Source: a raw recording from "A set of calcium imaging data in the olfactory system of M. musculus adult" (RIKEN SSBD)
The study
In vivo two-photon GCaMP imaging of the adult mouse olfactory system (sensory neuron cell bodies, their axon terminals in olfactory bulb glomeruli, and mitral/tufted cell dendrites and cell bodies), comparing activity during nasal airflow and during odors at several dilutions.

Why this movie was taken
It is one of a series of repeated trials on the same field (posterior3) at airflow rates 100, 200 and 300 (probably mL/min); this is rate 100, trial 3. It shows mitral/tufted cell dendrites in glomeruli of a living mouse; the GCaMP variant is not recorded. Both panels show the same 509 x 509 µm field. Left: fluorescence in gray, lightly smoothed. Right: dF/F against the mean of 0-9 s, blurred by 4 µm; black no change, red +30%, yellow +80%, white +150% or more, blue -25%, cyan -50%. There are 104 frames, 0.429 s apart, each a 3-frame running mean, from 0.0 to 44.2 s. Airflow times are not recorded; onset near 13 s is inferred from other sampled trials, and the end is unknown. Motion and bleaching are uncorrected. Sniffs are not resolved; fast flicker or banding may be aliasing.

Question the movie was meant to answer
Does mitral/tufted dendrite fluorescence change with nasal airflow at this rate, and if so where, when and in which direction?

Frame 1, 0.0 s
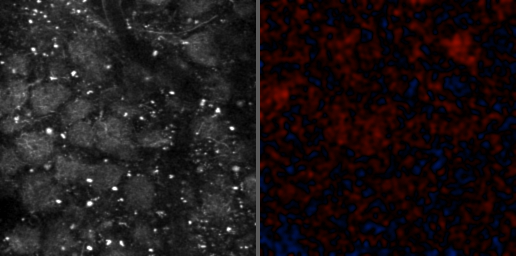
The mitral and tufted cells of the olfactory bulb gather odor input here through their apical dendrites, whose tufts fill the glomeruli: the rounded, faintly fibrous GCaMP patches, roughly 50-90 µm across, packed most densely on one side of the field. Dark gaps between them are probably periglomerular cell bodies and unlabelled tissue, and the dark branching strip is probably a surface blood vessel. Small bright puncta may be autofluorescent granules or indicator aggregates, so I would not read them as active dendrites.

In each glomerulus, axons of sensory neurons sharing one odorant receptor release glutamate onto these tufts; depolarization admits calcium and brightens GCaMP, while local interneurons inhibit both the axon terminals and the tufts. In other work airflow alone excited sensory axons in about half of glomeruli, by amounts that differed between glomeruli (reviewed in PMC13116878), so airflow without added odor could excite some glomeruli and, through interneurons, suppress others. The experiment tests this.

Airflow has probably not begun. The tufts sit slightly above their own 0-9 s mean across much of the field, by about 2% on average and 5-9% in several glomeruli, most clearly one beyond the vessel and one at the lateral edge. The lateral-edge excess also opens the repeat trials, which suggests a start-of-recording effect more than spontaneous firing, though breathing-linked activity could contribute.

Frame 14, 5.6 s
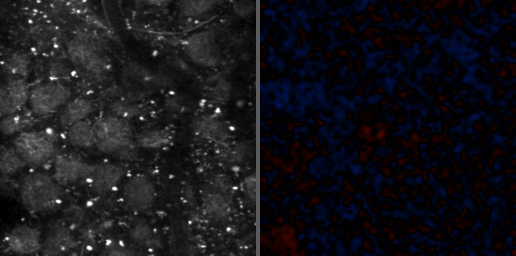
The mitral and tufted cells are still in their resting state, with no lasting field-wide response, but their tufts are not silent. Small calcium fluctuations fill whole glomeruli and differ between neighbours. The lateral-edge glomerulus falls below its mean by 1.7 s, rises slightly above it near 3.9-4.3 s and is low again now. The glomerulus beyond the vessel slides from above to below its mean, while one in the far corner goes the opposite way.

Because these weak changes, mostly 4-9%, follow glomerular outlines and are out of step, shared motion or pixel noise explains them poorly. Probably each glomerulus follows its own spontaneous or breathing-driven receptor input, shaped by local inhibition; unresolved sniffs could alias into slow waxing and waning. A dip here means less calcium than average, not necessarily active inhibition.

The broad initial excess fades within 0.9 s: too fast for slow bleaching, so it was either a brief shared activation or a start-of-recording effect.

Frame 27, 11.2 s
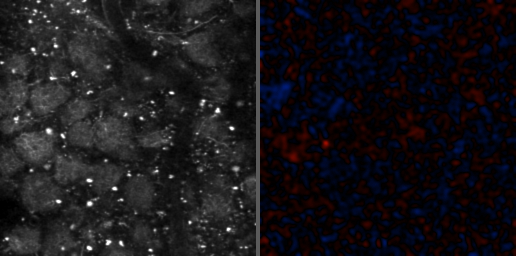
The mitral and tufted cells are still in spontaneous activity, probably before airflow, and single glomeruli now produce clearer, brief calcium transients. The tufts of the large central glomerulus, barely raised at 5.6-6.4 s, fill almost to their border at 9.4-9.9 s, about 12% above mean, then fade by 11.2 s. A smaller neighbour reaches about 10% from 7.7 to 8.6 s amid a weak, widespread rise, and is back at its mean by 9.4 s.

Such glomerulus-wide filling suggests that sister mitral and tufted cells share a burst of receptor input, perhaps spread by dendritic coupling. The neighbour's fall could reflect lateral inhibition or simply its own calcium decay; timing alone cannot separate them. The far-corner glomerulus alternates high, low, high between 5.6 and 7.7 s, there reaching about 11%, and is low again at 9.4 s, which fits aliased breathing-linked input.

The lateral-edge glomerulus rises at 7.3 s but is low again at 11.2 s. Any airflow response must therefore outlast or exceed these fluctuations. The compact spot at 11.2 s is probably a shifted granule.

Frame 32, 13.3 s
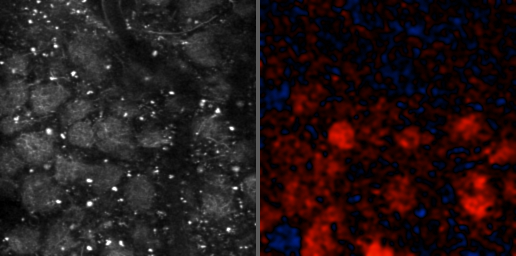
Mitral and tufted cells in many glomeruli are now excited together, probably as airflow reaches the nose. At 12.9 s the tufts show only weak, mixed deviations; one frame later several fill with calcium, to roughly 20-35% above mean. The strongest are the small round glomerulus beside the large central one, a large one across the field and two at the far edge. This synchrony exceeds the earlier out-of-step fluctuations, and the stable anatomy argues against a focus shift.

Airflow probably drives pressure-sensitive receptor neurons, whose glutamate depolarizes the tufts; residual odor in the air or a changed sniff could contribute. The response is selective: the large central glomerulus barely rises, and the vessel-side region stays mostly near baseline. Weak signal between glomeruli may be other processes or out-of-focus light.

The far-corner glomerulus falls from above to below its mean, possibly through lateral inhibition, though it alternated before. The lateral-edge glomerulus was already low, so its dip is not evidence of airflow suppression.

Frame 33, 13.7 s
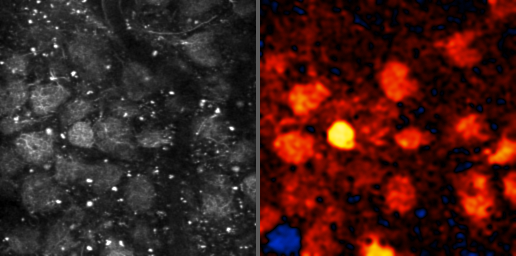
Mitral and tufted cells are now strongly driven, and the response is both growing and recruiting more glomeruli. The small round glomerulus climbs from about 25% to nearly 100% above its mean in one frame and fills sharply to its border, which suggests that its sister cells fire together. Strong receptor input probably drives this, perhaps amplified by external tufted cells and glutamate spillover within the glomerulus.

Two lateral neighbours, one glomerulus beside the vessel and another farther along that side, rise from near baseline to roughly 25-45%, so the vessel-side quiet at 13.3 s was partly a later or slower onset. Different receptor sensitivities or synaptic delays could cause this stagger, though frame averaging blurs its timing.

The large central glomerulus still responds only weakly, and a glomerulus beside the far corner barely grows while others climb. The far-corner glomerulus keeps falling, from about 5-7% to 13-15% below its mean, so its loss of calcium builds alongside the excitation. That makes suppression more plausible; reduced receptor input could look the same. The lateral-edge glomerulus swings from slightly low to 10-15% above its mean, so its dip was not suppression: it joins the excitation.

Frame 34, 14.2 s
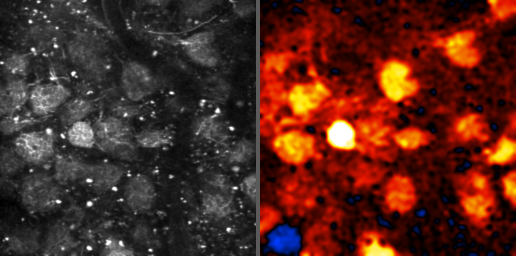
Mitral and tufted cells are still gaining calcium, but their glomeruli now diverge in time course. The small round glomerulus climbs from nearly 100% to at least 150% above its mean, and its tufts brighten visibly in the raw fluorescence. The vessel-side glomerulus more than doubles its response, to roughly 80%, and its lateral neighbours reach about 65-80%; a glomerulus cut by the field edge on the far-corner side is stronger still, near 85-110%. The large glomerulus across the field, an early responder, gains only about a quarter, so starting first does not mean growing longest.

Receptor input probably keeps building in some glomeruli while adaptation or presynaptic inhibition limits it in others. Calcium accumulation and GCaMP's slow rise, along with frame averaging, could also prolong the climb.

The large central glomerulus now joins at roughly 35-45%, in streaks rather than evenly, perhaps because only some of its dendrites are driven; the lateral-edge one reaches about 35%. The far-corner glomerulus deepens to about 15-20% below its mean as excitation spreads, which strengthens the case for suppression without showing whether its input fell or inhibition rose.

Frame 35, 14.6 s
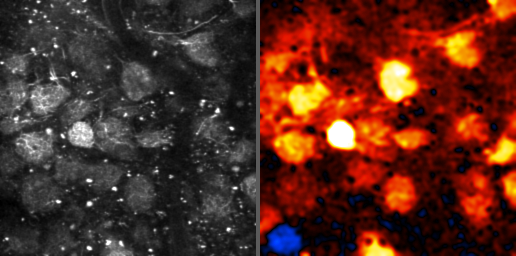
Mitral and tufted cells are moving from a shared rise into separate courses: calcium still climbs in some glomeruli, holds in others and already falls in a few. The vessel-side glomerulus gains most among those the display can follow, from roughly 80% to 110-130% above its mean, and the upper lateral neighbour rises to about 90-100%. The large early responder across the field drops to roughly 35-40%, and the weak excitation in the dim glomeruli and neuropil on the far-corner side, including the glomerulus below the small round one, fades toward baseline.

Early decline beside continued growth argues against one common gain change or focus drift. Receptor adaptation, presynaptic inhibition or feedback from periglomerular cells probably curbs input locally, though sniff-linked cycling could also produce a dip.

The small round glomerulus is past the dF/F ceiling, but its raw fluorescence still climbs, to an estimated 200% above its mean. The large central glomerulus keeps the same streaks, supporting activity in a subset of its dendrites. A thin process leading to the glomerulus beyond the vessel brightens too, perhaps a dendrite carrying calcium, though slight motion could mimic this. The far-corner glomerulus reaches about 20% low.

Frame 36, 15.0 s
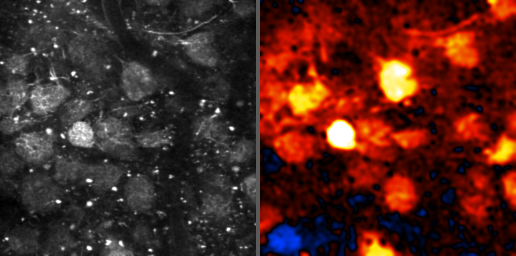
Mitral and tufted cells in many glomeruli are now losing calcium, while the most strongly driven ones hold theirs. The lower lateral neighbour falls most clearly, from roughly 60% to 35% above its mean. The glomerulus beyond the vessel and the narrow one beside the large central glomerulus decline too, and the large early responder across the field drops further, to about 20-25%. The vessel-side glomerulus stays near 100%, and the small round one remains at the display ceiling.

This split suggests that receptor input is adapting, or being curbed by presynaptic inhibition, in weaker glomeruli first; a pause between sniffs could also contribute.

Around the far-corner glomerulus, still about 25% low, the neighbouring tissue slips slightly below its mean, as does a patch at the lateral edge. Spreading lateral inhibition is possible, but fading out-of-focus excitation or a small focus drift could produce such weak dips. The large central glomerulus keeps its streaks, so its active subset of dendrites is still driven.

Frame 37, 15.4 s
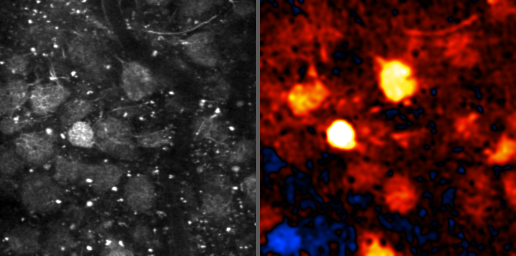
Mitral and tufted cells are losing calcium across most responding glomeruli, leaving a few with sustained excitation. The glomerulus beyond the vessel falls from roughly 60% to 25-30% above its mean, the lower lateral neighbour to about 15%, and the upper one from roughly 75% to 55%. The vessel-side glomerulus loses only about 10%, and the small round one stays at the display ceiling.

Passive calcium decay alone should shrink all responses by similar fractions, so the vessel-side tufts are probably still receiving input while drive to the others has dropped, through adaptation, presynaptic inhibition or the end of a sniff. The large central glomerulus's streaks now fade, so its active dendrites were not driven for long.

The thin process near the glomerulus beyond the vessel keeps its weak signal as that glomerulus fades, which weakens the suggestion that it carries the same activity. The far-corner glomerulus remains about 25% low; weak dips nearby spread slightly, perhaps through inhibition or fading out-of-focus signal.

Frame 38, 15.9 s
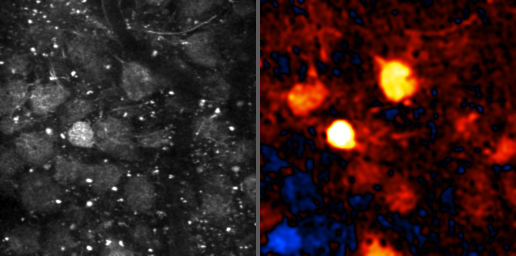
Mitral and tufted cells are losing calcium in every responding glomerulus, but strong activity persists in two of them. The upper lateral neighbour falls from roughly 55% to 45% above its mean, two glomeruli at the field's edges also dim, and the one beyond the vessel is close to baseline. The vessel-side glomerulus loses about 15% of its response, and the small round one, still above the dF/F ceiling, dims by about 10% in the raw fluorescence. Both decline more slowly than the rest, so both probably still receive receptor input, though slow calcium clearance after a strong response would also help hold the signal up.

A dim glomerulus near the far-corner one now dips as a unit, about 5% below its mean, where earlier there were only scattered dips. This match to its outline favours a local loss of drive, through lateral inhibition or reduced receptor input, over fading out-of-focus light alone. It is weak and must persist to count as suppression. The far-corner glomerulus stays about 20-25% low.

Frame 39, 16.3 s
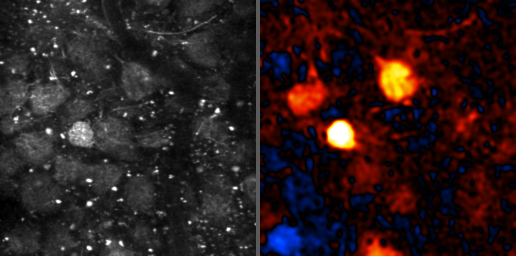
Mitral and tufted cells keep losing calcium where drive was weak, and the airflow response is narrowing to a few glomeruli. The far-edge glomerulus across the vessel falls fastest, from roughly 30% to 12% above its mean, while the upper lateral neighbour slips to about 35-40% and the edge glomerulus on the far-corner side to about 35-45%. The weak excitation between glomeruli also fades. Receptor adaptation or presynaptic inhibition probably underlies this, though a sniff pause remains possible.

The vessel-side glomerulus now declines unevenly: tufts on one side dim to about 60% while streaks elsewhere stay near 90%. Its dendrites may therefore differ in input, inhibition or calcium clearance, despite sharing one glomerulus. The small round glomerulus is still at the dF/F ceiling, but its raw fluorescence shows it declining too, to roughly 150%.

The dim glomerulus near the far corner stays about 5% low, too weak a change to build on yet. A patch above the upper lateral neighbour now dips similarly but needs to last. The far-corner glomerulus stays about 20-25% low.

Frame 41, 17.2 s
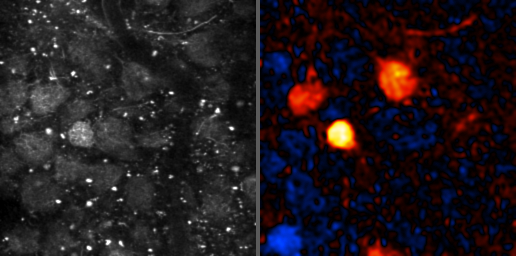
Mitral and tufted cells are now losing calcium fast even in the two most strongly driven glomeruli, so the airflow response is past its peak throughout the visible field. The small round glomerulus drops below the display ceiling, to roughly 100-120% above its mean, about half its estimated peak. The vessel-side glomerulus falls from roughly 75-80% to 45-50%, while the upper lateral neighbour slips only to about 30%. This reverses their earlier order of decline and suggests that drive to the vessel-side tufts has now weakened, through adaptation, presynaptic inhibition or a change in airflow or sniffing. The edge glomerulus on the far-corner side fades as well, to about 20-25%.

Weak dips of about 5% now appear in parts of the outer large central glomerulus, in the narrow one beside it and in the lower lateral neighbour. Reduced receptor input, outlasting inhibition or lost out-of-focus excitation could explain them. The patch above the upper lateral neighbour stays about 8% low, passing the persistence test for now, and the far-corner glomerulus remains about 20-25% low.

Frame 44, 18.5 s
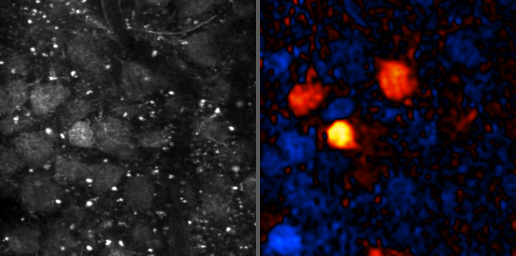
Mitral and tufted cells are settling into sustained excitation in three glomeruli, with weak calcium loss in many others. The small round glomerulus eases from about 120% to 85-100% above its mean, and the vessel-side one from roughly 50% to 35-40%, while the upper lateral neighbour holds near 25-30%. This slow, unequal decline suggests adapted but continuing receptor input, though slow calcium or GCaMP decay could contribute.

The dips now follow whole glomeruli. The lower lateral neighbour, strongly excited at 14 s, is now 12-14% low; the small one between the upper lateral neighbour and the small round one fills to its outline, about 10% low, and one across the vessel develops a weaker dip of 6-7%. Lateral inhibition or reduced receptor input fits these outlines better than noise, but their closeness to active glomeruli does not prove inhibition. Bleaching adds little, because the field as a whole is within 1-2% of its starting brightness.

The large central glomerulus instead sits about 8% up beside the small round one, probably from renewed weak drive, spontaneous activity or scattered light. The far-corner glomerulus stays about 25% low.

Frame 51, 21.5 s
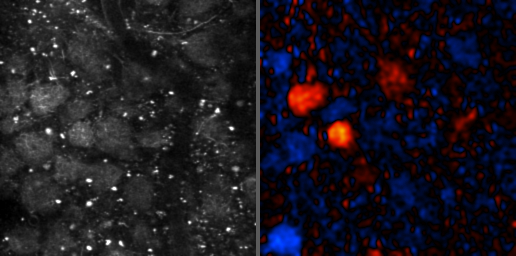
The mitral and tufted cells of the three active glomeruli no longer decline together. The vessel-side tufts lose about two thirds of their calcium signal, from roughly 35% to 10-15% above mean, and the small round glomerulus falls by half, from about 85-100% to 40-50%, both fairly smoothly. The upper lateral neighbour sags to about 18-22% until 20.6 s, then recovers to roughly 30%. Calcium clearance or bleaching alone would not hold it up, so its tufts are probably still receiving receptor input while drive to the other two adapts or is inhibited presynaptically. That the response persists in one glomerulus argues against a simple end of airflow, but does not exclude weaker flow.

The large central glomerulus's weak local rise is gone by 19.3 s, so it was a brief fluctuation rather than renewed drive. The far-corner glomerulus stays about 20-25% low and the small one between the active pair about 10% low, sustained as loss of input or lasting inhibition would predict. The latter dip does not relax as the small round glomerulus weakens, so nothing here ties it to that neighbour's activity.

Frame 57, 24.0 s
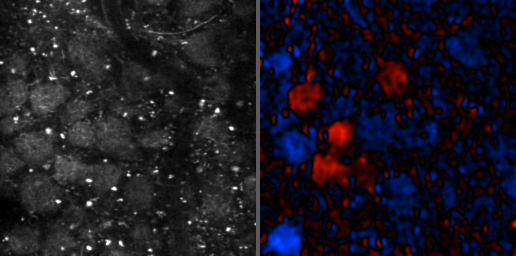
Mitral and tufted cells lose drive abruptly in two glomeruli while a previously quiet one becomes active. The upper lateral neighbour falls first, from about 30% to 12-15% above its mean by 23.2 s, so its recovery was short-lived. The small round glomerulus wavers between about 30 and 50% until 23.6 s, then drops to roughly 20% in one frame. Such a fast fall shows that slow GCaMP decay alone was not sustaining its earlier plateau; receptor input or tuft firing probably stopped. The vessel-side tufts stay near 10-15%.

From 23.6 s a glomerulus below the small round one fills to its outline, reaching 15-20%. In all five other trials checked in this field, at this and higher flows, it starts at the same time, so this is unlikely to be a spontaneous burst. At higher flow several held plateaus also collapse between about 23.2 and 24.0 s. Airflow probably ends near 23.4 s, silencing driven receptor neurons and triggering an off-type response. Release from the small round glomerulus's inhibition is a poor explanation, since at higher flow the newcomer rises while that neighbour is still strongly active.

The small glomerulus between the active pair now partly recovers from its dip, reopening a possible inhibitory link to them, whereas the far-corner one stays 20-25% low.

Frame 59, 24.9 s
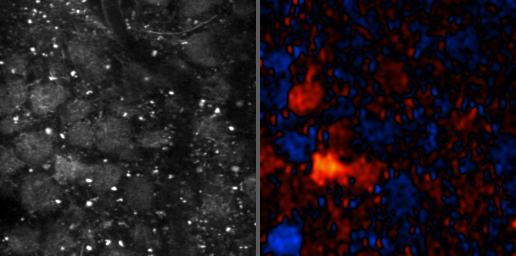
Mitral and tufted cells are switching which glomeruli they drive: the strongest airflow responders shut down while the newly active glomerulus climbs. Tufts below the small round glomerulus rise from roughly 15-20% to 30-35%, then 40-50% above their mean, and brighten in the raw fluorescence, so this is more than a baseline fluctuation. The small round glomerulus meanwhile fades from about 20% to 8%, and the vessel-side one from about 10% to 5%.

The opposite directions rule out one common drift. The same burst, at the same moment, recurs in the repeat trials, so it is locked to the stimulus: probably falling airflow excites a different set of receptor neurons, or releases these tufts from inhibition, an off-type response. The adjoining glomerulus rises more weakly, to about 15%, perhaps through its own input or scattered light, and the upper lateral neighbour recovers slightly to about 17-20%.

Dips in the large central glomerulus and across the vessel ease a little, which bleaching would not do; weakening inhibition or returning input could. The far-corner glomerulus begins to ease, from about 20-25% to 16-19% low, so its suppression starts to lift about a second after the excitation shuts down.

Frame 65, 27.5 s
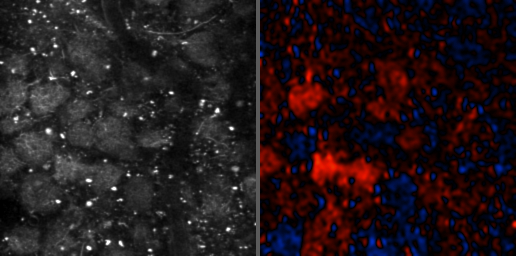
Mitral and tufted cells are letting go of both the late excitation and much of the suppression. Calcium in the newly active glomerulus peaks at 24.9-25.3 s, then declines from roughly 40-50% to 25-30% above its mean. The small round glomerulus lost about 40% of its signal in a single frame, so this slower fall probably reflects fading but continuing receptor input rather than GCaMP decay alone. The adjoining glomerulus instead holds and edges up to about 20%, so it is not just receiving scattered light from its neighbour and probably has its own drive.

The far-corner glomerulus relaxes clearly, from 16-19% to 7-8% low, and the patch above the upper lateral neighbour returns to about baseline. Recovering input or waning inhibition fits this and rules out bleaching as the main cause. The vessel-side tufts regain a little, to about 9%, and weak excitation appears beside the far-corner glomerulus. Rebound or resumed ordinary breathing after airflow could explain this, but a small focus drift could add a broad rise. The dim glomerulus beside the adjoining one remains about 4% low, so recovery is not uniform.

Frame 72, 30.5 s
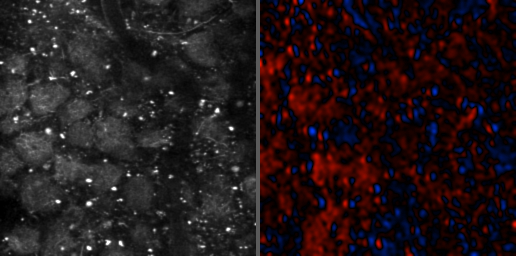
Mitral and tufted cells are returning toward their resting state, with both late excitation and remaining suppression shrinking. The newly active glomerulus declines from roughly 25% to 12% above its mean, its adjoining partner from about 20% to 10%, and the upper lateral neighbour from about 18% to 10%. The vessel-side tufts also lose about half of their small regain, so that was not a lasting rebound.

Calcium recovers to about baseline in the far-corner glomerulus by 28.3 s, and in the outer large central one and the dim one beside the adjoining pair. Waning inhibition or restored receptor input probably ends these dips.

The lower lateral neighbour does more than recover: from a few percent low, it fills to roughly 11-14% above its mean at 29.6-30.0 s, then fades by 30.5 s. This resembles the brief transients before airflow, so spontaneous or breathing-linked input probably drives it again. The small round glomerulus ends only about 3% low, too little to read as post-response inhibition.

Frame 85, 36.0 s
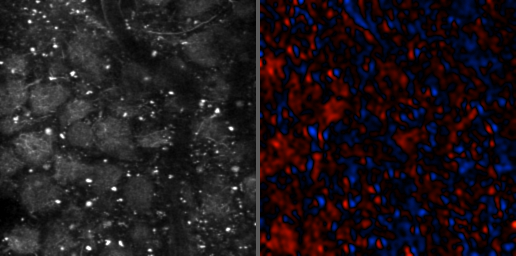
The mitral and tufted cells are back to independent, small fluctuations, with no sign of a renewed shared airflow response. The lower lateral neighbour swings: its calcium falls to about 5% below its mean at 31.3-31.7 s, then rises to roughly 10% above by 33.9-34.3 s and partly holds there. Excitation and decline alternating within one glomerulus suggest changing breathing-linked or spontaneous receptor input rather than a lasting after-effect of airflow; aliased sniffs could set the apparent rhythm.

Two glomeruli suppressed during airflow now rise above their mean. The small one between the upper lateral neighbour and the small round one reaches about 15% at 31.7-32.6 s and again at 35.2 s, so its tufts can again be driven. The far-corner glomerulus climbs to about 10-13% by 34.3-36.0 s, and in the repeats it also goes above its mean after recovering: a rebound, or its own lively resting input restored. The upper lateral neighbour fades after 33.5 s, and the late pair ends near baseline.

The large central glomerulus dips only briefly around 33.0-33.5 s, while weak lows across the vessel are small enough to include slight drift; bleaching is unlikely, because the field as a whole has not dimmed.

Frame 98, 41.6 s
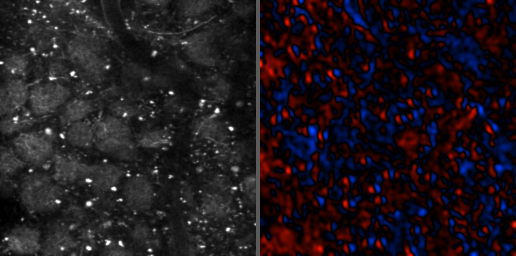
The mitral and tufted cells remain in independent resting fluctuations, with no renewed shared response. The lower lateral neighbour again swings most: its calcium drops from roughly 7% above its mean to 5% below by 37.8 s, recovers within half a second and peaks at about 20-25% at 39.1 s, brightening in the raw fluorescence, holds near 16-18% at 39.9 s, then is slightly low again at 40.8-41.6 s. Its sister tufts probably follow bursts and pauses in breathing-linked or spontaneous receptor input, with aliasing possible. The irregular, whole-glomerulus reversals fit neither bleaching nor drift, and they set how large a change one glomerulus can make without airflow.

Other glomeruli follow their own courses. The far-corner one swings between about 2% and 13% above its mean, highest at 41.2 s. The small one between the former active pair fades after 36.0 s, the adjoining late glomerulus rises only briefly near 38.6 s, and the large central one dips weakly at 40.8 s. The dip across the vessel lifts at 39.5-40.3 s and returns by 41.2 s, so bleaching alone does not explain it; fluctuating input or slight focus change could.

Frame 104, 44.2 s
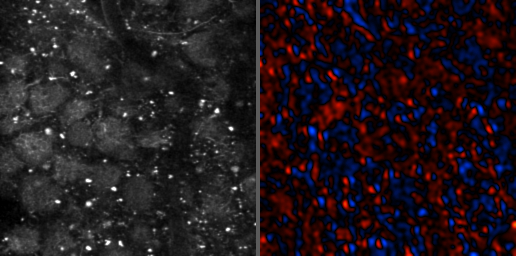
Mitral and tufted cells end the trial in independent resting fluctuations. The lower lateral neighbour swings again: its calcium deepens slightly to about 7% below mean at 42.1 s, turns to about 12% above by 43.3 s, and is near baseline at 44.2 s. The upper lateral neighbour rises weakly at 42.1-42.5 s, then fades slightly below its mean, while the small glomerulus between it and the small round one fills to about 13% and stays raised. This stagger suggests separate spontaneous or breathing-linked receptor inputs; it need not mean activity passes between them.

Overall, tuft calcium did change from about 13 s, probably with airflow: strong excitation in many glomeruli, mostly gone within 3-4 s and decaying over about 10 s in a few, with weaker decreases elsewhere, deepest in the far-corner glomerulus. Responses beyond 50% or lasting many seconds clearly exceed these resting swings; isolated 10-20% changes do not. The same onset, suppression and late burst recur in the repeats and at higher flow, so they are locked to the stimulus, and the late burst probably follows its end near 23.4 s. Whether the decreases reflect inhibition or lost input remains unresolved.

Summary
Mitral and tufted cells receive sensory-neuron glutamate through dendritic tufts in glomeruli, while local interneurons restrain this input. Tuft GCaMP reports the resulting calcium. Before about 13 s, individual glomeruli fluctuate weakly and out of step, by about 12% at most. At 13.3 s many gain calcium together, probably as airflow drives pressure-sensitive receptor neurons. By 14.2 s the small round glomerulus exceeds 150% above its mean, on the way to an estimated 200% at 14.6 s, and several others reach 60-100%, while the far-corner one sinks to 15-20% low, and 20-25% within seconds.

From 14.6 s the responses diverge. Most fade by 16.3 s, an edge glomerulus by about 19 s, but the vessel-side, small round and upper lateral glomeruli stay excited for many seconds, suggesting different adaptation or presynaptic inhibition. Weak dips spread elsewhere. At 23.6-25 s the small round glomerulus shuts down while one below it rises to a peak near 40-50%. The far-corner glomerulus recovers between about 24.5 and 28.3 s, then rises slightly above its mean. Small independent fluctuations continue to 44.2 s.

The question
Yes, with attribution inferred. Tuft fluorescence clearly changes from 13.3 s, in both directions. Excitation is widespread but selective at 14.2 s, strongest in the small round, vessel-side, lateral neighbour and some edge glomeruli, and narrowed to a few by 16.3 s. The far-corner glomerulus decreases for over 10 s; weaker dips elsewhere are less certain, though some persist for seconds. The large or lasting responses exceed resting swings, which reach about 25%. Bleaching and drift are too small to explain them.

Airflow timing is not recorded, but three repeats at this flow show nearly the same map and time course, and one trial each at 200 and 300 adds plateaus that collapse near 23.4 s. That makes a stimulus lasting from about 13 to 23.4 s the likely cause and chance sniffing unlikely; residual odor in the air stream is not excluded. The decreases could be inhibition or lost input. Dim resting tufts, as in the vessel-side glomerulus, inflate dF/F, so amplitudes do not rank drive.

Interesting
1. Neighbouring glomeruli keep different time courses: the large early responder fades within about 2 s, whereas the small round one stays raised until 23.6 s. At rates 200 and 300 the early responder holds a partial plateau, so how long drive lasts depends on flow as well as on the glomerulus. Receptor-specific sensitivity, adaptation or presynaptic inhibition could cause this. I am confident of the difference, not its cause. Test: image axon terminals and tufts together across flow rates, blocking GABA-B receptors.

2. The far-corner glomerulus is suppressed from 13.3 s until about a second after the presumed end of airflow, in every trial checked, slightly more deeply at higher flow. This could be lasting lateral inhibition or withdrawn tonic, breathing-linked input. I am confident of the decrease, unsure of its mechanism. Test: measure its terminals' calcium and glutamate, record sniffing, and silence local interneurons.

3. A glomerulus with only a brief, weak onset response becomes active from 23.6 s and peaks at 24.9-25.3 s, with a weaker adjoining partner. Its timing is the same in all six trials checked, so a spontaneous burst is unlikely; it is probably an off-response to falling airflow, or rebound from its own inhibition. I am fairly confident that it is stimulus-locked, less so of its cause. Test: log flow and vary its duration; an off-response should follow the end.

